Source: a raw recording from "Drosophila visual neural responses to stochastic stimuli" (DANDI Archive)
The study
The authors altered ion channel expression in single cell types of the fly motion-detection circuit to ask how input timing sets speed tuning. T4 (light edges) and T5 (dark edges) are direction-selective; T4 receives excitation from Mi1 and Tm3 and inhibition from Mi4 and CT1.

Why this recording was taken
It is one of many, across manipulations and controls, and was not chosen for what it shows. A living female Drosophila overexpresses the potassium channel slowpoke in Mi1; T4 and T5 carry GCaMP6f (brighter when calcium rises). Two-photon imaging of the optic lobe, 930 nm excitation. Left: fluorescence, fixed contrast. Right: dF/F against each pixel's 25th percentile, -47.6% (black) to +270.4% (white), dim pixels damped. The clip is the first 780 of 12762 raw frames, 4 averaged per frame (about 0.31 s), 0 to 59.69 s at the stated 13 Hz (a header says 3 Hz, taken as an error). Smoothed by 1 px; already motion-corrected, so black margins and jumps can occur. Stripes or uniform flicker are probably stray stimulus light. Scale and orientation are unknown; stimuli in this clip are not stored.

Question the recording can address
Does T4/T5 calcium change during this minute, and if so where and when?

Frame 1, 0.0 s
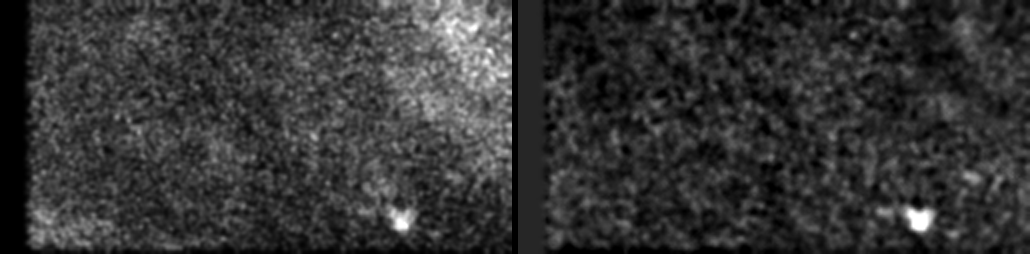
T4 and T5 are the fly's first direction-selective neurons: T4 dendrites in the medulla read moving light edges, T5 dendrites in the lobula read moving dark edges, and both send axons to the lobula plate, where known work shows four layers, each tuned to one direction. T4 gains its selectivity by combining inputs that arrive from neighbouring points in the eye with different timing: fast cholinergic excitation from Mi1 and Tm3, and inhibition from Mi4 and CT1. Here Mi1 carries extra slowpoke, a calcium-activated potassium channel that probably speeds its repolarisation and so may alter the timing T4 receives. T5 lacks this direct Mi1 drive, but GCaMP6f labels both types, so brightness alone cannot separate them.

At this moment most of the labelled tissue is near its low calcium level, with only noise-like grain in dF/F. One compact structure is the exception: it is bright in fluorescence and strongly above its own baseline, so its calcium is probably raised, perhaps in a single terminal, neurite or small cluster. The broad glowing region at one corner shows little matching dF/F, which fits denser labelled neuropil or higher resting fluorescence better than activity. Whether a stimulus drives the active spot is unknown.

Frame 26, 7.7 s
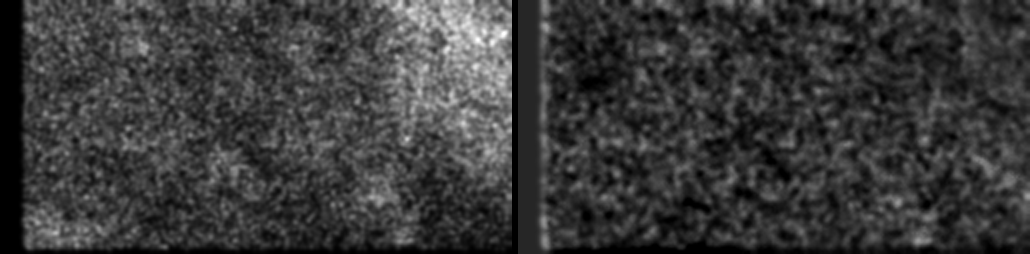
The active structure loses its calcium signal in two steps over these seconds, while the rest of the labelled T4/T5 tissue stays near baseline. Its dF/F falls to less than half within the first 1.2 s, rebounds to near its starting level at 1.8 s, then declines through a few small bright fragments until about 3.7 s and is close to the surrounding noise by 5-6.5 s. This decline supports the earlier reading of a transient calcium rise rather than a permanently bright structure.

Calcium is probably being pumped out of the cytosol and into stores once entry falls. The rebound suggests a second pulse of calcium entry, which with some lingering entry would explain a tail far longer than the decay of GCaMP6f. The tissue moves slightly at the rebound, so a brief return to sharper focus could contribute, although the nearby dim neuropil remains visible. The fragments may be separate terminals or branches of one or more neurons. The onset came before the recording, so its trigger is unknown, and the decay alone cannot be attributed to slowpoke in Mi1.

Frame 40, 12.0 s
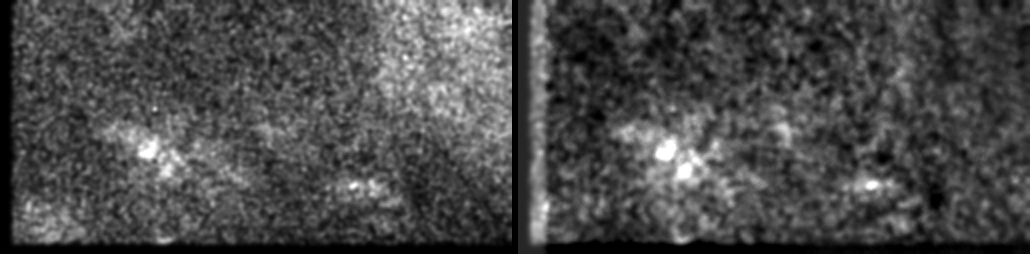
Calcium activity now begins to travel along a band of T4/T5 neurites after the quiet spell. It starts at one compact site at 11.4 s, strengthens and stretches along the band at 11.7 s, and by 12.0 s that site has faded while two neighbouring puncta with a diffuse halo, farther along the same band, are strongly raised. A more distant patch on a parallel line is raised too. The tissue shifts at 11.7-12.0 s, but by far less than the distance between successive sites.

Each site is probably a group of dendrites or terminals where excitation depolarised the cells and opened calcium channels. Because T4 and T5 are retinotopic, an object or edge moving across the eye would recruit neighbours in this order; independent spontaneous events would not be expected to line up along a band.

Before this, a separate small patch, already faintly visible at rest near the far end of the band, rose slowly from about 8.6 s, peaked near 10.5 s and was falling by 11.1 s. Its slow course makes it a different kind of event, either weak sustained entry or a focal change. The broad bright region stays steady, still favouring resting fluorescence there.

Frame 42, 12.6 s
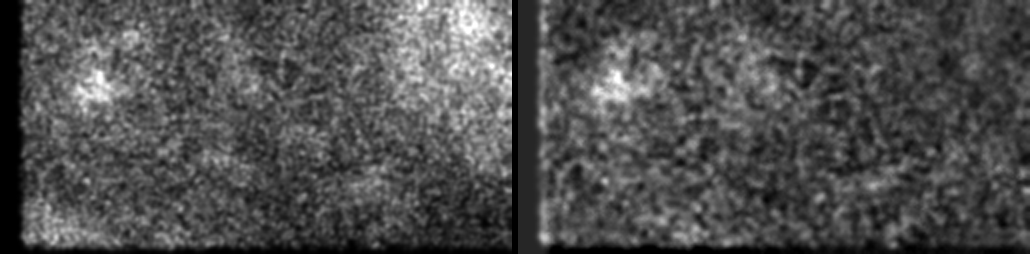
Calcium activity is passing between neighbouring groups of T4/T5 neurites, one step after another along the band. The two puncta raised at 12.0 s fade as smaller spots beside them and a diffuse area farther along become active at 12.3 s. By 12.6 s only that farther area stands out clearly, more compact but weaker in dF/F than the original puncta. The distant patch dims almost in place while tissue farther along its own line begins to rise, so a second group is recruited in parallel. The tissue shift is several times smaller than the advance.

With the start at 11.4 s, this one-way sequence now covers five successive time points, which fits a moving stimulus crossing adjacent points of the retinotopic map, with successive columns depolarising and then recovering. Several other flies recorded in the same way are also active at these clip times, which favours visual drive over spontaneous events, although the stimulus itself is not recorded. The fading within 0.3-0.6 s is within reach of a fast GCaMP: in fly L2 neurons the related jGCaMP7f half-decays in about 0.28 s (PMC10060165). Which cell type is responding, and whether slowpoke in Mi1 shapes this timing, cannot be told here.

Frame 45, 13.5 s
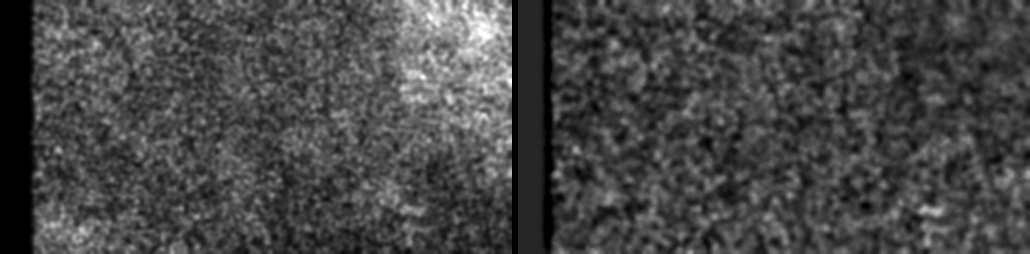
The T4/T5 activity reaches the far end of its path and then returns toward low calcium, ending this burst. At 12.9 s the patch that dominated at 12.6 s is weaker, while two small sites at the end of the band and a diffuse area at the end of the parallel group are at their own peaks. By 13.2 s only faint traces remain, and by 13.5 s the group is at noise level. Excitation has probably moved out of the imaged part of the map, letting the cells repolarise and clear calcium, with GCaMP6f lagging behind.

This last step is weak and spread over several spots, but it continues the same order, so the whole crossing takes about 1.5 s from first site to last. That supports a stimulus moving across retinotopic neighbours rather than loosely synchronised input. The brain also shifts a little during the fade, so a focal change may sharpen it.

A small spot elsewhere rises weakly in dF/F at 13.2-13.5 s, but it lies by a faintly fluorescent structure, so displacement could mimic calcium entry.

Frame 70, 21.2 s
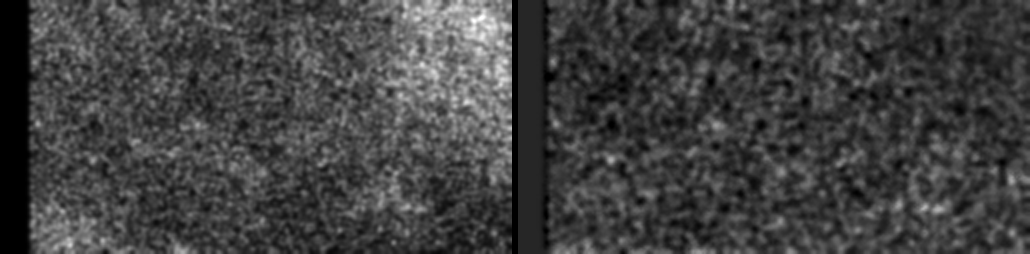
The labelled T4/T5 neurites stay mostly quiet for these nearly eight seconds, with calcium close to its low level and no event as strong as the earlier ones. The burst therefore looks like a discrete episode, fitting brief excitation that ended rather than continuous input. Whether the stimulus paused, or moved to points of the eye whose neurites lie outside this plane, cannot be told.

The one possible exception is a faint, diffuse rise between about 15.7 and 17.8 s in neuropil far from the persistently bright region, visible in both fluorescence and dF/F and gone by 18.5 s. It covers several sites at once without any order, and the tissue is displaced over the same two seconds. A change in focal plane therefore explains it better than shared weak depolarisation.

The weak spot beside the faint structure from 13.5 s fades and is hinted at again at 21.2 s. This is too close to noise to count as calcium entry, and displacement still explains it.

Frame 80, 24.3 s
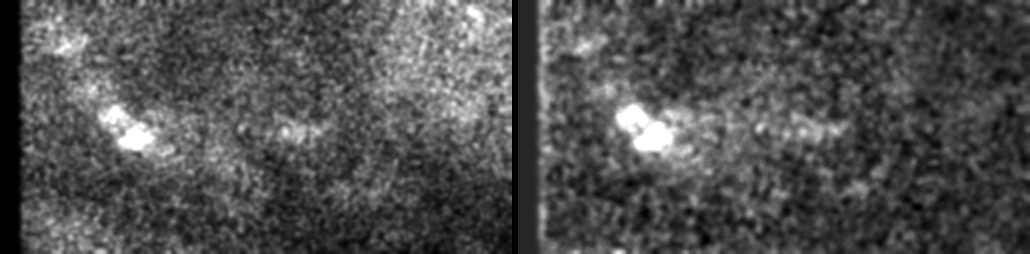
The T4/T5 neurites enter a second burst of calcium activity after staying quiet until 22.8 s. One small site is strongly raised by 23.4 s and spreads to an adjoining point at 23.7 s; at 24.0 s a weaker glow extends along the band beyond it, and by 24.3 s the first site has faded and two touching puncta far along the same band are strongly active, with a weaker patch beyond them. The tissue shifts in these seconds, but by far less than the distance between sites, so different neurites are responding in turn.

The order matches the episode that began at 11.4 s, 12 s earlier: the start lies in the same small region, the same band is used and the direction is the same. This fits a repeated visual stimulus driving retinotopically neighbouring cells in turn, and weakens independent spontaneous events. Whether exactly the same puncta are reused is uncertain. The site that was active at 0 s lies off this band and does not take part.

A patch at the far end of the band begins a weak rise at about 23 s, before the wave reaches it, so this first part of its signal probably has another source, either slow calcium entry or a change in focus.

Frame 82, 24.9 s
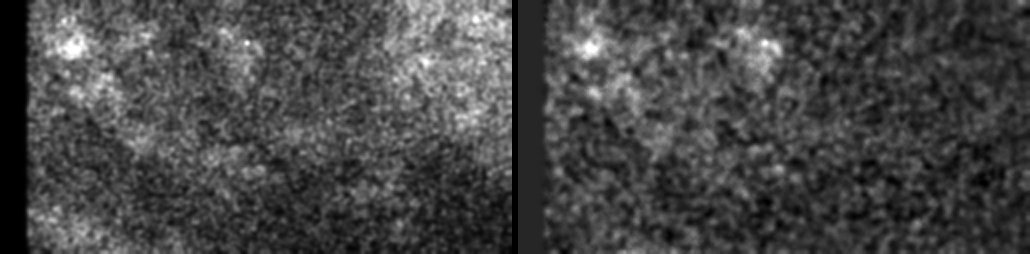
The second burst passes along a chain of T4/T5 neurites: as calcium falls in the two touching puncta, it rises at sites farther along the same band. By 24.6 s the puncta have dropped sharply, adjoining tissue is moderately active and the previously weak patch beyond it has strengthened. By 24.9 s that far patch is the strongest point on the band. The tissue drifts slightly the other way along the imaging plane, so drift cannot explain this advance.

The order closely repeats that of 12.0-12.9 s, about 12 s earlier, and again takes about 1.5 s from the first site to the last. This strengthens the case for a repeated stimulus crossing neighbouring retinotopic points in the same direction. A second group advances in parallel: the elongated patch active at 24.3 s gives way at 24.6 s to another patch farther along, which broadens by 24.9 s. One moving pattern probably drives both groups, as expected if both contain copies of the same retinotopic map. Responding cell type and any slowpoke effect remain unresolved.

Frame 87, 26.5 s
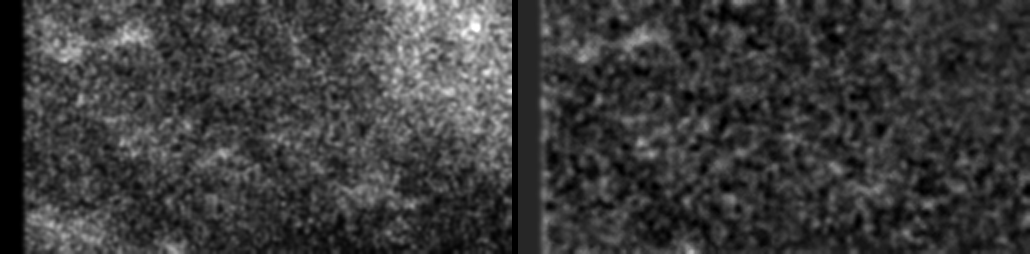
The second burst has reached the end of its path and winds down unevenly: most T4/T5 neurites clear their calcium within about a second while two sites at the end of the band stay raised. The separate patch that had broadened at 24.9 s is nearly gone by 25.2 s. The strongest point on the band weakens but persists, and a site beside it rises from about 24.9 s, is clear by 25.8-26.2 s, then dims slightly at 26.5 s. Meanwhile two neighbouring spots farther back along the curved band are briefly brighter again at 25.5 s and fade.

The sweep itself therefore lasts about as long as the first, and what differs is the lingering end. A signal held for over a second needs continued calcium entry, or a change of focus, because GCaMP6f decays faster than that. One of these sites was already rising before the wave arrived, so its persistence probably does not come from the sweep alone. A thin curved strand of labelled neurites also shows more clearly along the band in these seconds, which makes some focal contribution plausible.

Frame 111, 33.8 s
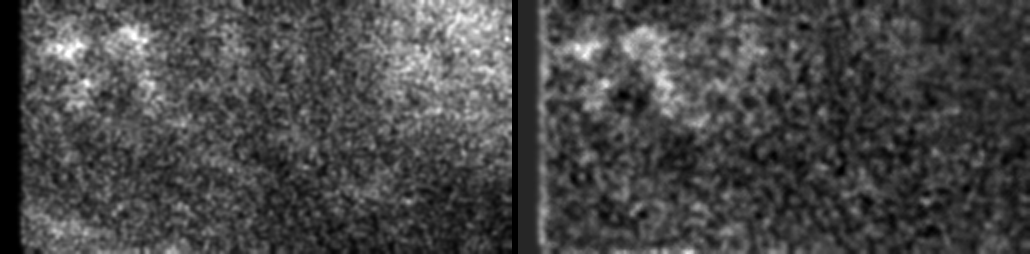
The T4/T5 neurites along the band return to low calcium by about 27.7 s, while the two sites at its end that outlasted the second burst stay raised. One holds a nearly level modest signal. The other dips near 28.5 s and then climbs gradually from about 29.5 s to 33.5 s, showing paired puncta on the way, and a third, weaker site beside them appears from about 31-32 s. At 33.5 s a new episode starts at the climbing site, and by 33.8 s calcium is raised in a curved band of neurites running away from it.

The slow plateaus probably reflect weak sustained depolarisation, or resting fluorescence newly in focus; the sudden extension along the band fits a pulse of excitation opening calcium channels in adjoining T4/T5 branches. A fainter rise in the parallel group at the same moment suggests that it is recruited too.

This episode starts about 10 s after the second began, against 12 s between the first two, and it starts at the end where those two finished.

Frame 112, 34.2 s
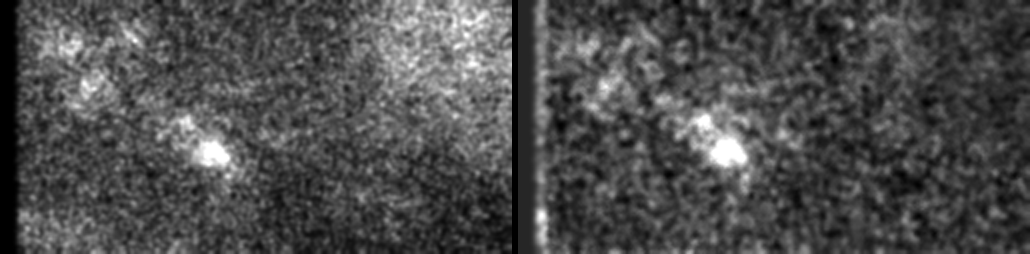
The third episode moves to a new group of T4/T5 neurites, where calcium rises steeply within about 0.3 s. A strong site and a smaller punctum beside it now lie just beyond the end of the curved band that was active at 33.8 s, in tissue that was then near baseline. The band and the broader patch at its start have largely lost their signal. The brain shifts slightly, but by much less than the distance to the new site. The abrupt onset fits strong depolarisation opening calcium channels.

Activity again passes from neighbour to neighbour, but in the opposite direction to the first two episodes, and along a second strip of neurites beside the first. A site midway along the first strip, strongly raised in both earlier sweeps, now stays low. T4 and T5 cells of opposite preferred direction send their axons to adjacent lobula plate layers (PMC5582866), so the two strips could be two such layers responding to a stimulus whose direction has reversed. That is a guess: the tissue is not identified and the stimulus is not stored. Any slowpoke effect cannot be judged.

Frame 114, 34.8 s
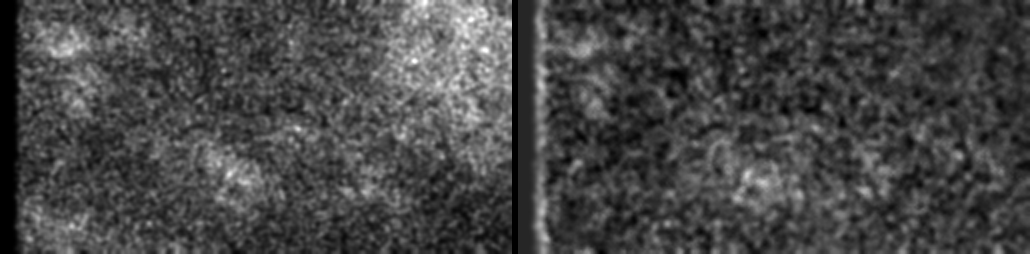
The third episode advances one more step before its strong calcium signal collapses. By 34.5 s the site that dominated at 34.2 s has faded to a diffuse patch, and an adjoining site farther from the earlier band is now the strongest. A small, separate spot off to one side also rises, at a point on the parallel group that was active in the second burst. The weakly raised spots near where the episode began stay almost in place, so drift cannot account for this step. It supports recruitment of successive retinotopic neighbours, as an edge moving the opposite way to that in the first two bursts would produce, though without a stimulus record that remains a guess.

By 34.8 s only a weak, broad patch remains around and slightly beyond the last strong site, and the side spot is nearly gone. Excitation has probably ended or moved out of the imaged part of the map, and calcium is being cleared. The strongest site loses about 60% of its signal in one 0.3 s step, equivalent to a half-decay near 0.23 s. That is close to the 0.28 s measured for jGCaMP7f in fly L2 neurons (PMC10060165), so no unusual clearance is needed.

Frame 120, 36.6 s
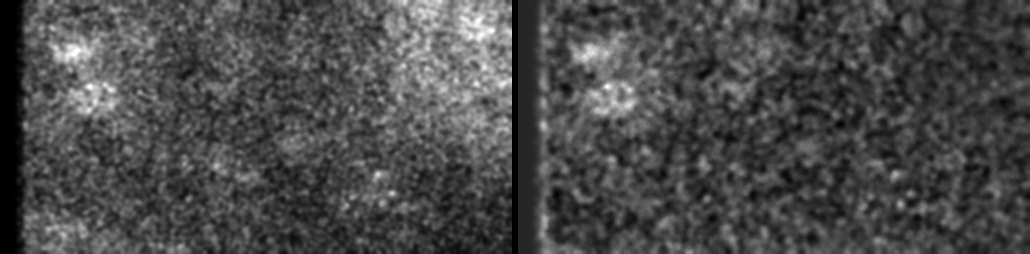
The third episode is over along the band, while two neighbouring T4/T5 sites near where it began keep a modest calcium signal that now grows again. The weak patch around the last strong site is at noise level by 35.1 s, and no further site takes over. One of the paired sites has stayed raised since before the second burst swept past it, more than ten seconds ago; the other, at a point both earlier sweeps crossed, has been rising slowly since about 31 s. One brightens at 36.0 s, the other at 36.3 s, and both stand out in fluorescence and dF/F at 36.6 s, though below the peaks of the sweeps.

Such persistence far exceeds the usual GCaMP6f decay after one brief input, so weak, continuing excitation probably sustains calcium entry. A slow change in focus, bringing brighter structures into the plane, could look the same, and the tissue does jitter here. At 36.6 s one site forms a rough ring, perhaps a cluster of terminals or a cell body with a dim nucleus. Its brief responses in the two earlier sweeps favour neurites, but one noisy frame cannot decide.

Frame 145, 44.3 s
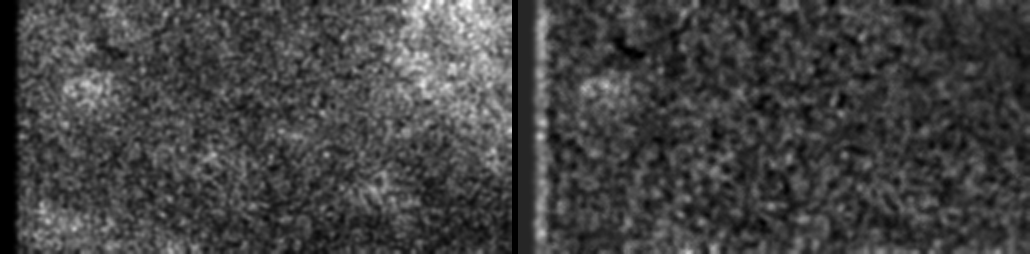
One T4/T5 site keeps a modest signal for most of these nearly eight seconds, while its neighbour falls by about half by 38.2 s and the strips used by the sweeps stay quiet. The persistent site is strongest near 38 s, gains a pair of brighter puncta on one side at 40.6 s, loses them by 41.8 s, and has dropped to about half its peak at 44.3 s.

A plateau this long far outlasts GCaMP6f decay, so it needs continuing calcium entry, or is resting fluorescence brought into focus by slow drift. The resting pattern elsewhere in the plane has hardly changed since the quiet periods before the plateau, so a large refocusing of the tissue is unlikely, but a small local one cannot be excluded. The puncta could be brief calcium entry in adjoining terminals, and the neighbour's separate loss fits either ending excitation or a local focal change.

No strong burst follows, so my suggestion that such a plateau precedes an episode is weakened. A hollow outline like that at 36.6 s returns in some frames, for example at 39.7 and 42.2 s, so it may be real structure, such as terminals around a gap.

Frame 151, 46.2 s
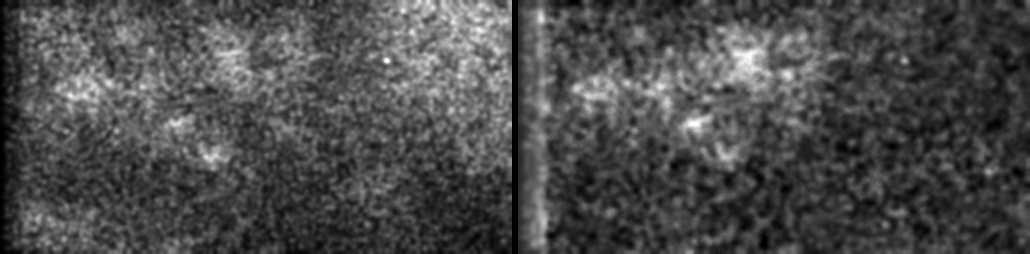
The T4/T5 neurites enter a fourth episode after staying quiet through 45.2 s. Faint spots at 45.5 s give way by 45.8 s to strongly raised calcium in a chain of puncta and a second cluster nearby. By 46.2 s both have faded, and puncta farther along from the chain plus a broader, diffuse patch beyond the second cluster are active.

The chain and the cluster advance side by side, and both run the way the third episode did, opposite to the first two. The chain also uses the strip of the third episode rather than that of the first two. This repeat favours a moving stimulus that again crosses the eye in the reversed direction, depolarising retinotopic neighbours in turn. The second group was active in sweeps of both directions, with its order reversing, so it probably mixes cells of different tuning or responds less selectively. The persistent site stays almost in place, so the visible tissue shift cannot explain these steps. The surrounding haze is confined to this neuropil, which fits weaker activity in many fine branches better than uniform stimulus light.

The persistent site brightens only slightly and does not lead the burst. This episode starts about 12 s after the third, following intervals of 12 and 10 s.

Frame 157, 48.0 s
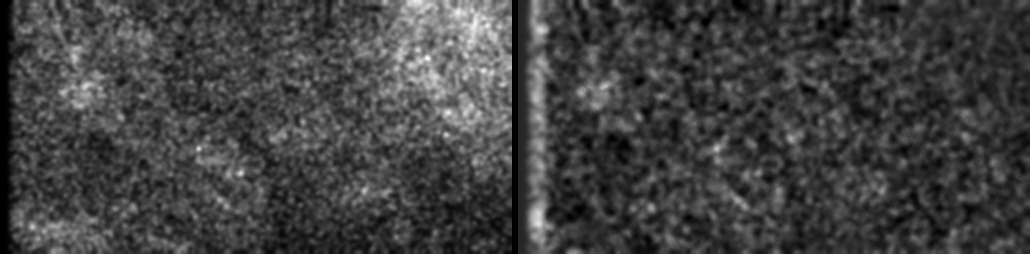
The fourth episode peaks one step farther along and then collapses. By 46.5 s an elongated cluster of T4/T5 neurites, overlapping and extending beyond the deeper puncta of 46.2 s, has strongly raised calcium. The diffuse patch has faded, and a smaller site ahead of it is active. By 46.8 s the cluster has dimmed into a broad patch while the smaller site persists weakly. The third time point strengthens the case for parallel advance along two neighbouring groups, probably as a moving stimulus depolarises retinotopic neighbours in turn.

A faint rise still farther along at 47.1-47.4 s could be a last weak step, but dim resting structures lie there and the tissue is shifting, so displacement could mimic it. By 47.7-48.0 s these neurites are near baseline, suggesting that excitation has ended.

The long-lasting site instead brightens modestly at 47.1-47.7 s, after the burst, then dims. This supports its separate behaviour, through either independent calcium entry or changing focus.

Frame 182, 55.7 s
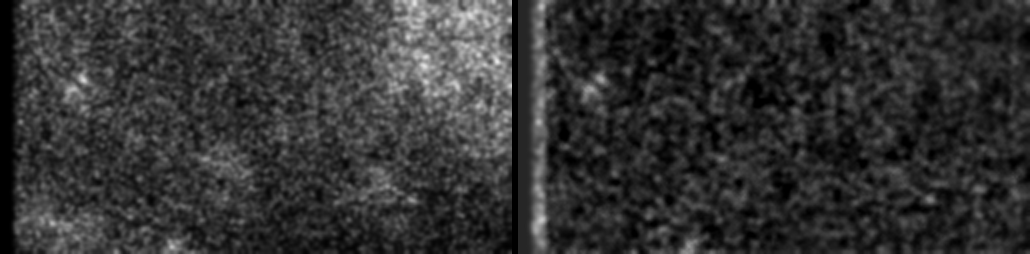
The T4/T5 neurites stay near low calcium after the fourth episode, and no site rises as strongly as in the earlier bursts. This quiet spell resembles those after the earlier episodes, fitting discrete bouts of excitation. Whether the stimulus paused or moved to points of the eye outside this plane remains unknown.

The long-lasting site keeps a modest signal but changes form: it is broad at 51.7 s, has one bright punctum at 53.2 s, is faint at 54.5 s and shows two adjoining puncta at 55.7 s. The puncta may be brief calcium entry in separate terminals, but tissue movement, clear at 51.7 s, could bring different parts into focus. Its persistence far beyond GCaMP6f decay allows either continuing calcium entry or a focal contribution. The resting pattern in the rest of the plane stays close to that of the preceding quiet period, so focus is not clearly the better explanation.

A curved strand visible in fluorescence at 49.2 s has little matching dF/F, suggesting resting neurites. A recurrent spot at the field's edge could simply be moving into view.

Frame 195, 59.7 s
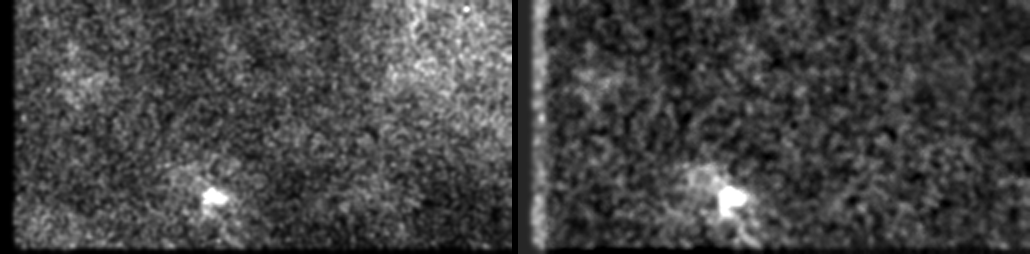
The T4/T5 neurites begin a fifth episode as the clip ends, after staying near low calcium through 59.1 s. One compact site is clearly raised at 59.4 s and by 59.7 s is intensely bright in fluorescence and dF/F, beside a weaker, diffuse patch and a short extension. The core is probably strongly depolarised dendrites or terminals with open calcium channels. The long-lasting site shifts far too little for displacement to explain this. The episode starts in the region where the first two sweeps began, which suggests a return to their direction, but the clip ends before any advance can be read.

The long-lasting site loses its puncta after 56.3 s and stays diffuse and weak, again not leading the burst.

Over the minute, T4/T5 calcium rises in brief bouts that sweep along strips of neurites, starting about 10-14 s apart: two sweeps one way, then two the opposite way along a neighbouring strip. Another fly with the same manipulation shows bouts at nearly the same clip times with the same reversal, so a shared visual stimulus is the likely cause. What that stimulus was, and any slowpoke effect, are not established.

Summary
T4 and T5 compute motion direction from differently timed inputs at neighbouring points of the eye, and calcium entering their depolarised neurites brightens GCaMP6f. Here T4/T5 calcium rose in brief bouts separated by quiet. One site was already active at 0 s, rebounded at 1.8 s and decayed over about 5 s. Four bouts then swept along strips of neurites, each crossing in about 1.5 s: at 11.4-12.9 s, 23.4-24.9 s, 33.5-34.8 s and 45.5-47 s; a fifth began at 59.4 s. The first two ran one way along one strip. The third and fourth ran the opposite way along a neighbouring strip, and the fifth began where the first two had. A further group of neurites beside them was active in the four completed sweeps and reversed its order with them. Three neighbouring sites at one end of the strips also kept slow, modest signals, in overlapping periods from about 23 s to the end, from weak continuing calcium entry or local change in focus. The brightest corner showed little matching dF/F, fitting resting fluorescence. The bouts started 12, 10, 12 and 14 s apart, so there was no strict rhythm.

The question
T4/T5 calcium changes during this minute: the movie answers that clearly. The site active at 0.0 s is gone by 13.5 s, calcium is raised in patches and a curved band of other neurites at 33.8 s, and yet another site is intensely active at 59.7 s. These rises appear in both fluorescence and dF/F, and the length of each sweep is many times the tissue shift. "Where" is answered in part: activity uses two adjacent strips and a parallel group. Without scale or orientation I cannot firmly assign them to the medulla, lobula or lobula plate, or to T4 or T5. The cause is probably visual. Of five other flies recorded the same way, four were active at overlapping clip times, most closely one of the same genotype and one with a different manipulation; a genetic control also had bouts, but not at matching times. The stimulus is not stored, and any effect of slowpoke in Mi1 is not answered.

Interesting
1. The sweeps reverse direction and change strip: a site midway along the first strip was four to seven times stronger in the first two sweeps, and one on the second strip about three times stronger in the next two. Adjacent lobula plate layers receive T4/T5 axons of opposite preferred direction (PMC5582866), so two such layers could explain this. I am confident of the reversal, moderately so of its being stimulus-driven, and less of the layers. Drift or a change in depth between sweeps could also move activity to another strip. Showing edges in both directions repeatedly in an identified plane would test it.

2. Recovery is uneven. Some sites lose about 60% of their signal within 0.3 s, which GCaMP kinetics allow, while the 0 s site takes about 5 s with a second rise on the way. This could mean sustained or repeated input to some branches. Confidence is low to moderate, because focal shifts may contribute. Faster volumetric imaging with a calcium-insensitive red marker would separate these.

3. Three neighbouring sites stay modestly raised for many seconds, one after another, and one began to rise before the second sweep reached it. This may be tonic calcium entry or local refocusing; the resting pattern elsewhere hardly changed, which argues against a large drift but does not decide. The same red marker would test this: drift should change both signals, calcium only GCaMP6f.

